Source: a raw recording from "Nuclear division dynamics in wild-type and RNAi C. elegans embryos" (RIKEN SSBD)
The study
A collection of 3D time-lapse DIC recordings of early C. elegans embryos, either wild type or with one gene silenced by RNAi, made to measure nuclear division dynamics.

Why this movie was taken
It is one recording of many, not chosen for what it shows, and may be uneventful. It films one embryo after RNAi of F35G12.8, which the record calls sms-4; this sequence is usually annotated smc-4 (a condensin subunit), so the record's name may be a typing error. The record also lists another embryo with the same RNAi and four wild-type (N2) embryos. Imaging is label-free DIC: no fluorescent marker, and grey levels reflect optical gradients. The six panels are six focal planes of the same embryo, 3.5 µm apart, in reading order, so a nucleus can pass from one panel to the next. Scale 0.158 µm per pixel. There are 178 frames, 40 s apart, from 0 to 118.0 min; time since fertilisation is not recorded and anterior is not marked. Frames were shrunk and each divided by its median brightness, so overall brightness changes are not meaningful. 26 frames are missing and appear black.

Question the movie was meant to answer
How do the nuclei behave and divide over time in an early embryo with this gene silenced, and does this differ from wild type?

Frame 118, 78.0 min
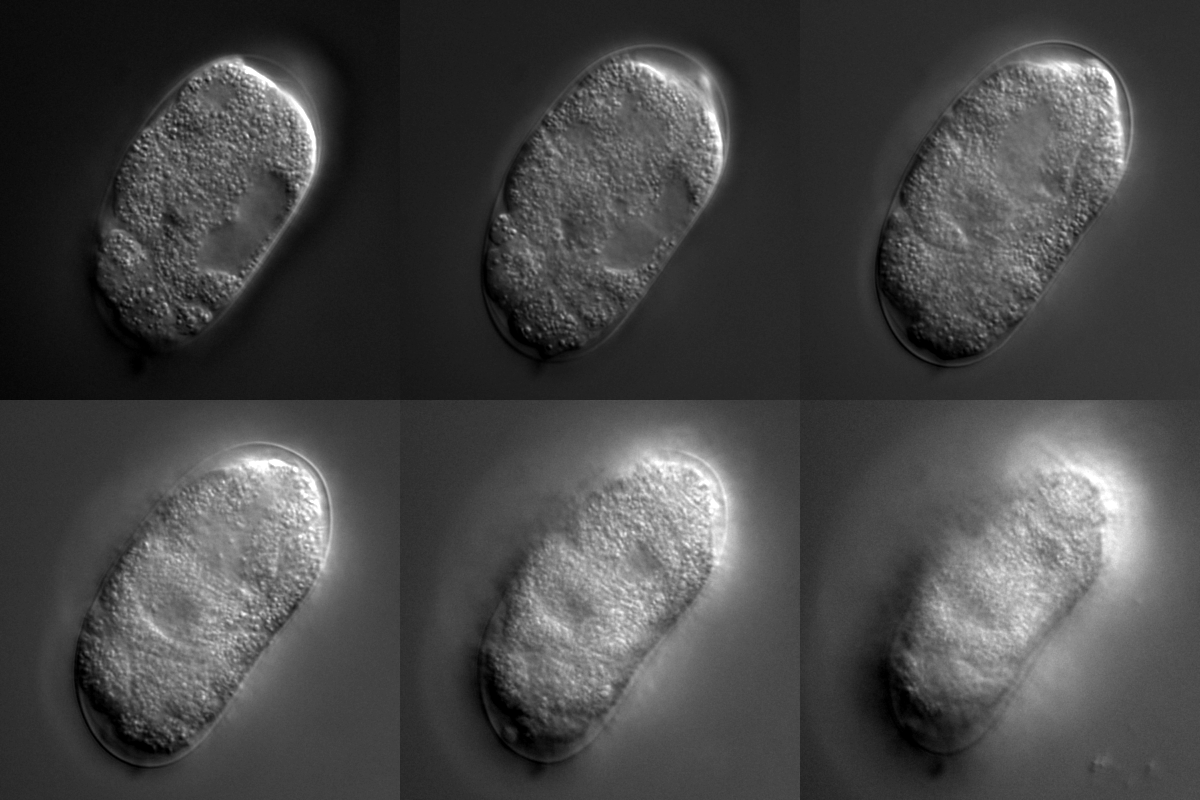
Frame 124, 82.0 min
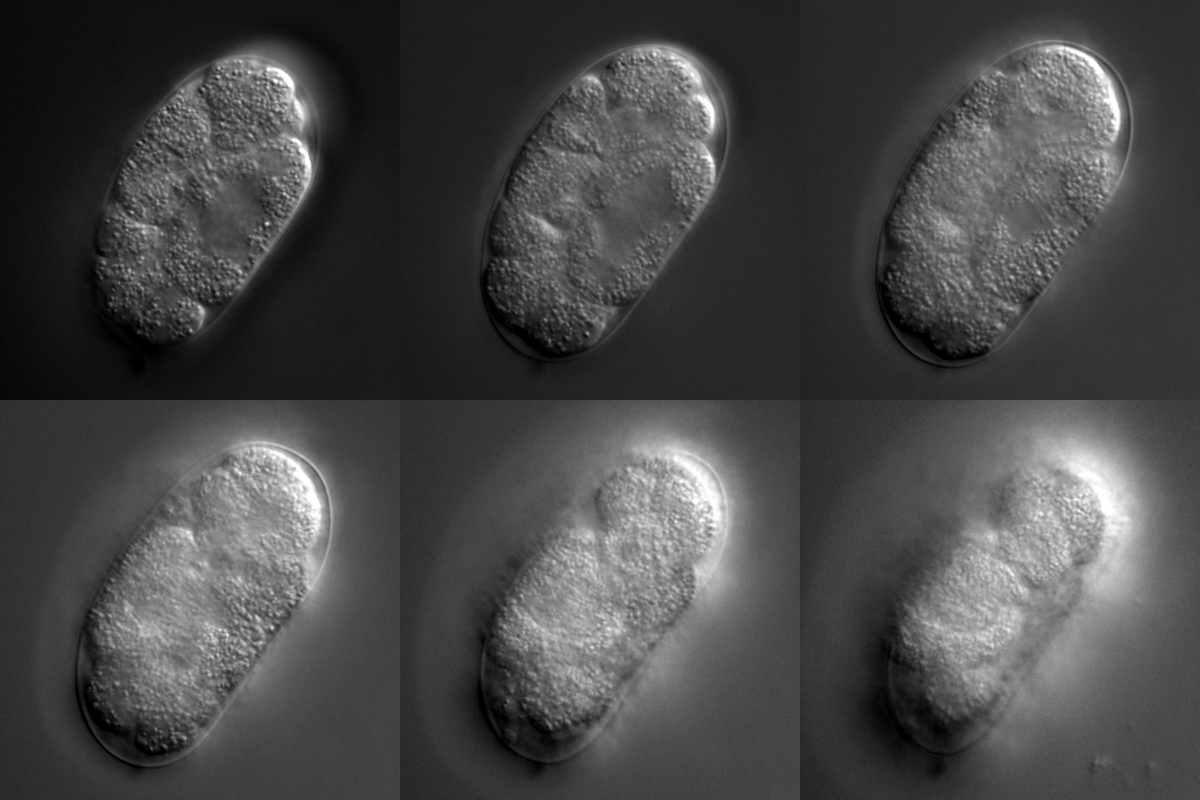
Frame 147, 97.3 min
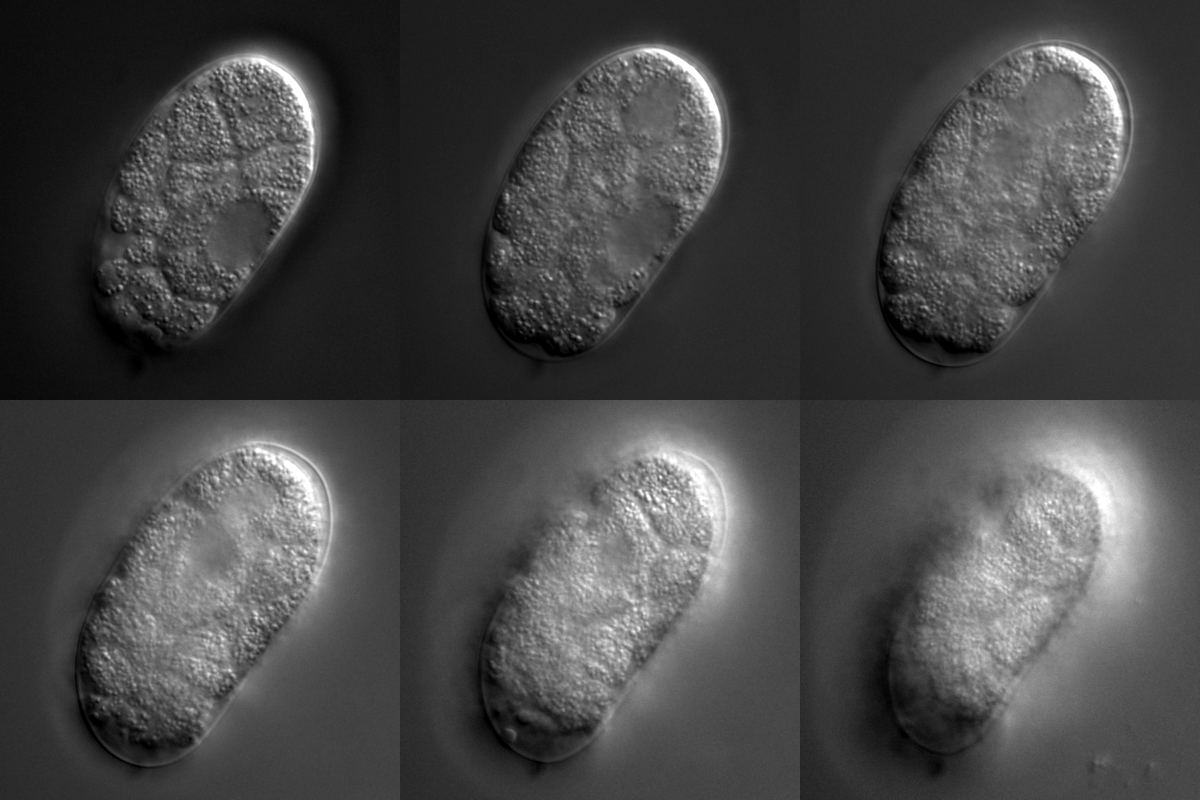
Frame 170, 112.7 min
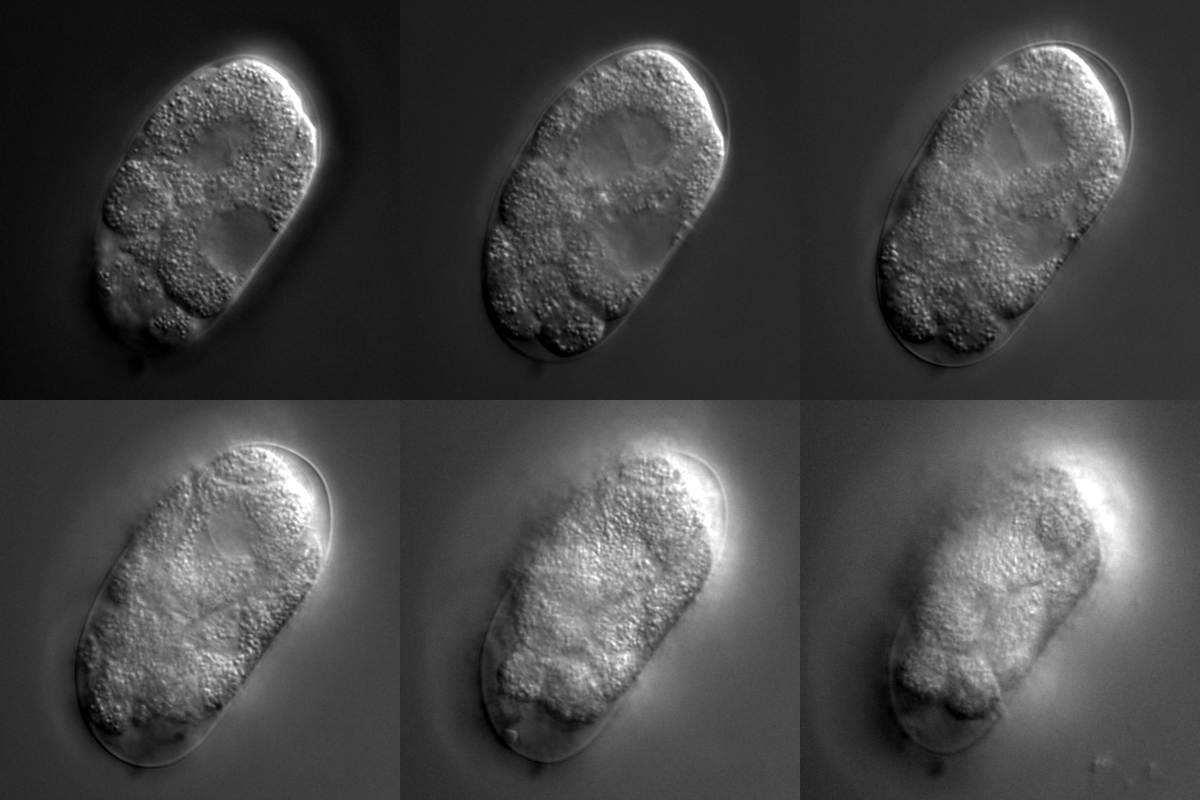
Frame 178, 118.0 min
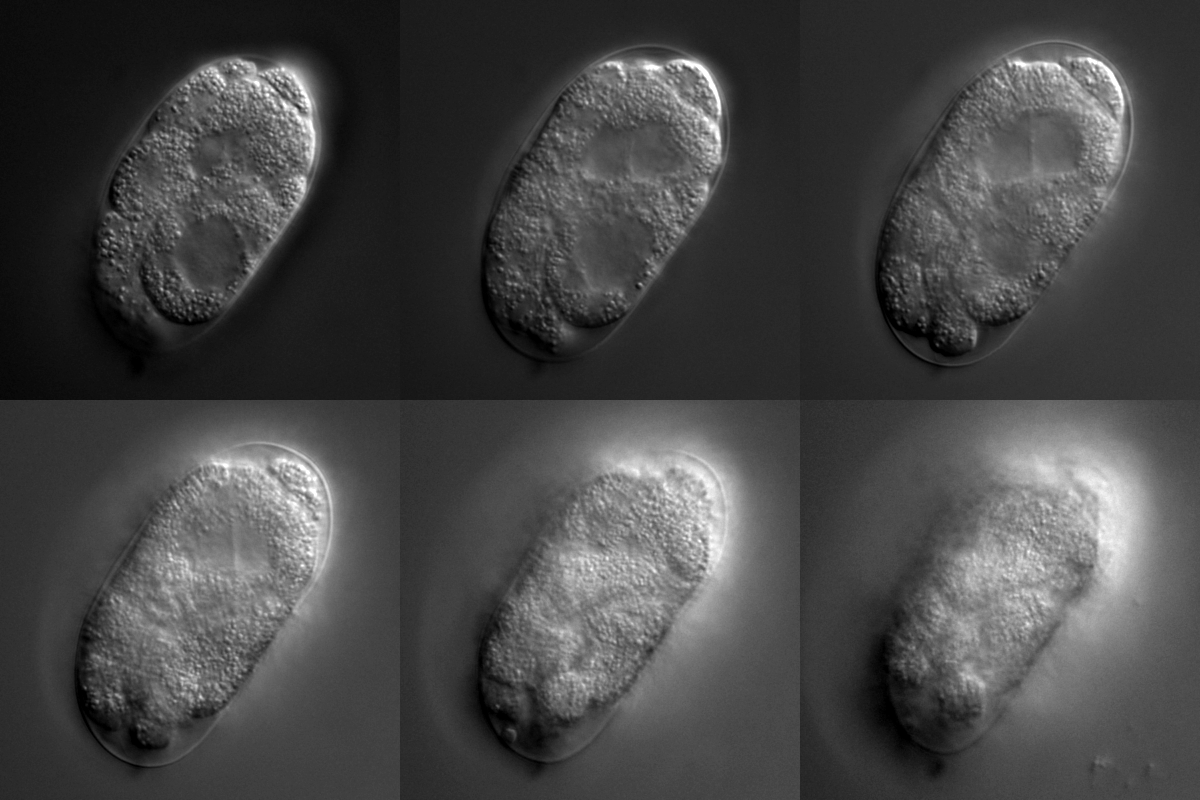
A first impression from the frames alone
Large nuclei pack against straight borders without visible fusion, and more than one line may be present. Seen: posterior and central nuclei draw from about 10 to 6 µm apart. From 105.3 min they abut, and by 112.7 min thin straight lines cross the joint clear area; a border persists at 118.0 min and reaches a deeper plane. Inference: the nuclear envelopes are probably pressed flat, like soap-film contacts between equally pressurised bodies. More than one line could mean three nuclei, a sliver of trapped cytoplasm or a fold within one envelope. A cell membrane running between them is a less likely alternative, because no boundary is followed through the surrounding granules.

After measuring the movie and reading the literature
Two large nuclei meet at a flat wall
In one worm embryo treated to silence a chromosome-packing gene, two enlarged nuclei come together late in the movie and stay side by side with a straight border between them, but unlabelled images cannot tell whether that border is their own pressed envelopes or a cell membrane.

What the border is made of cannot be settled here. That needs a membrane and an envelope marker, and the substitute test in the pixels, following the line beyond the nuclei, did not discriminate.

What is seen is firm for one pair in one embryo. Near the upper-right pole, two large clear nuclei close from 10.1 to 7.4 µm between centres from 102.0 to 104.7 min. They touch at about 104-105 min, and a straight border lies between them from about 106 min to the end at 118.0 min. In nine of nine measured frames it stands far above parallel lines within the clear area, and it crosses three planes by the end. The panels are single planes and the line is visible without averaging, so processing did not make it.

A second faint edge also exceeds its nulls in six of seven frames, twice narrowly. By eye it is the far margin of the left nucleus. No third nucleus is seen.

Earlier, the region cleaves at 80-82 min, its clear area is dumbbell-shaped at 86-92 min, and two nuclei lie apart with straight borders in the plane above. Those borders fade at 103-106 min, as the nuclei meet. This suggests an incomplete division whose daughter nuclei return, but their kinship, true border regression and the role of condensin are untested.

Flat contact between unfused nuclei is ordinary: pronuclei abut at the one-cell stage in four of four wild-type movies, the border clear in two and faint in two, and the literature describes their juxtaposed envelopes. So two envelopes pressed together suffice, and I put that at about 55%.

A cell membrane is a serious rival, at about one in three. The other RNAi embryo has a similar pair (one of one), with a border-like line beneath its joint in most frames, above all nulls in four of nine. In the main movie, 4 of 24 line extensions exceed the 95th percentile, averaged extensions at the lower end are as strong as the weaker end of a known cell border, and faint streaks reach toward the cortex. Against it, the line does not continue straight at the top, and nothing stands out in p0.

No source paper was found. A 2013 paper titled on condensin, chromatin bridges and cytokinesis failure in these embryos (title) could not be opened and may cover this. What remains new is a setting, not a principle.

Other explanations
(1) A plasma membrane between two cells whose nuclei lie against it (about 33%). FOR: in the other RNAi embryo the best vertical line in p1 lies at x 190-200 in 7 of 9 frames, beneath a p0 joint at x 186-198, and exceeds all five nulls in 4 of 9 frames; a border is visible there by eye. Seven of those 9 joint positions hit the search-box edge, so they are approximate. In the main movie, 4 of 24 line extensions score at or above the 95th percentile of random granular lines (about 1 expected). In frame-averaged strips, bottom extensions peak at 0.61 (p1), 0.54 (p2-mid) and 0.45 (p3) of the inner amplitude, 2-4 px off axis, as strong as the weaker end (0.41) of a known cell border. Faint streaks run from the joint toward the cortex in p3, frames 175-178. Near the joint in p4 the best line exceeds all nulls in 2 of 6 frames. AGAINST: straight-on extensions at the top are weak or negative (0.23, 0.04, -0.25, -0.24); p0 exceeds its nulls in 0 of 6 frames; the borders in p0 fade as the nuclei meet. (2) Third nucleus or trapped cytoplasm (about 7%): the second faint edge is real in 6 of 7 frames, but no third body is seen. (3) A fold within one envelope (about 4%): two bodies are seen approaching. (4) Optical or processing artefact (under 1%).

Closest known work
Nearest opened: PMC7544505 (passages). Wild-type C. elegans pronuclei lie juxtaposed with envelopes between them until breakdown, and persistent envelopes yield 'paired nuclei'. Same: abutting, unfused nuclei. Differs: one-cell stage, parental pronuclei, PLK-1 and lamin. Left as new: only the late stage and the condensin-RNAi setting, in one embryo plus one ambiguous second. PMC5373644 (opened, passages): SMC-4 belongs to condensins I and II; chromosome segregation defects are characteristic of condensin mutants; no abutting nuclei in the passages read. PMC8956289 (abstract only, not opened): pronuclear envelope scission. PMC3712122 (title only, from the reference list; not openable): 'Condensin and the spindle midzone prevent cytokinesis failure induced by chromatin bridges in C. elegans embryos'; it may already show this, unchecked. PMC11536048 (opened with search words, no match).

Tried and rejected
Single-frame extension test: the joint reaches the 95th percentile in 11 of 12 plane-frames (93rd in one), and 4 of 24 extensions also do; but the control border's own inner segment did so in only 1 of 4 frames, so the test is weak. The frame-averaged version was better but recovered the control well at one end only, so it does not exclude a membrane. The nearby-plane search was indecisive in the main movie; its wild-type joint contrasts (0.14-0.31) mostly hit box edges and are not relied on. My first draft misstated the p4 result as three of six frames (it is two) and gave the membrane rival 25%. Ten searches found no report of late abutting nuclei after smc-4 RNAi.

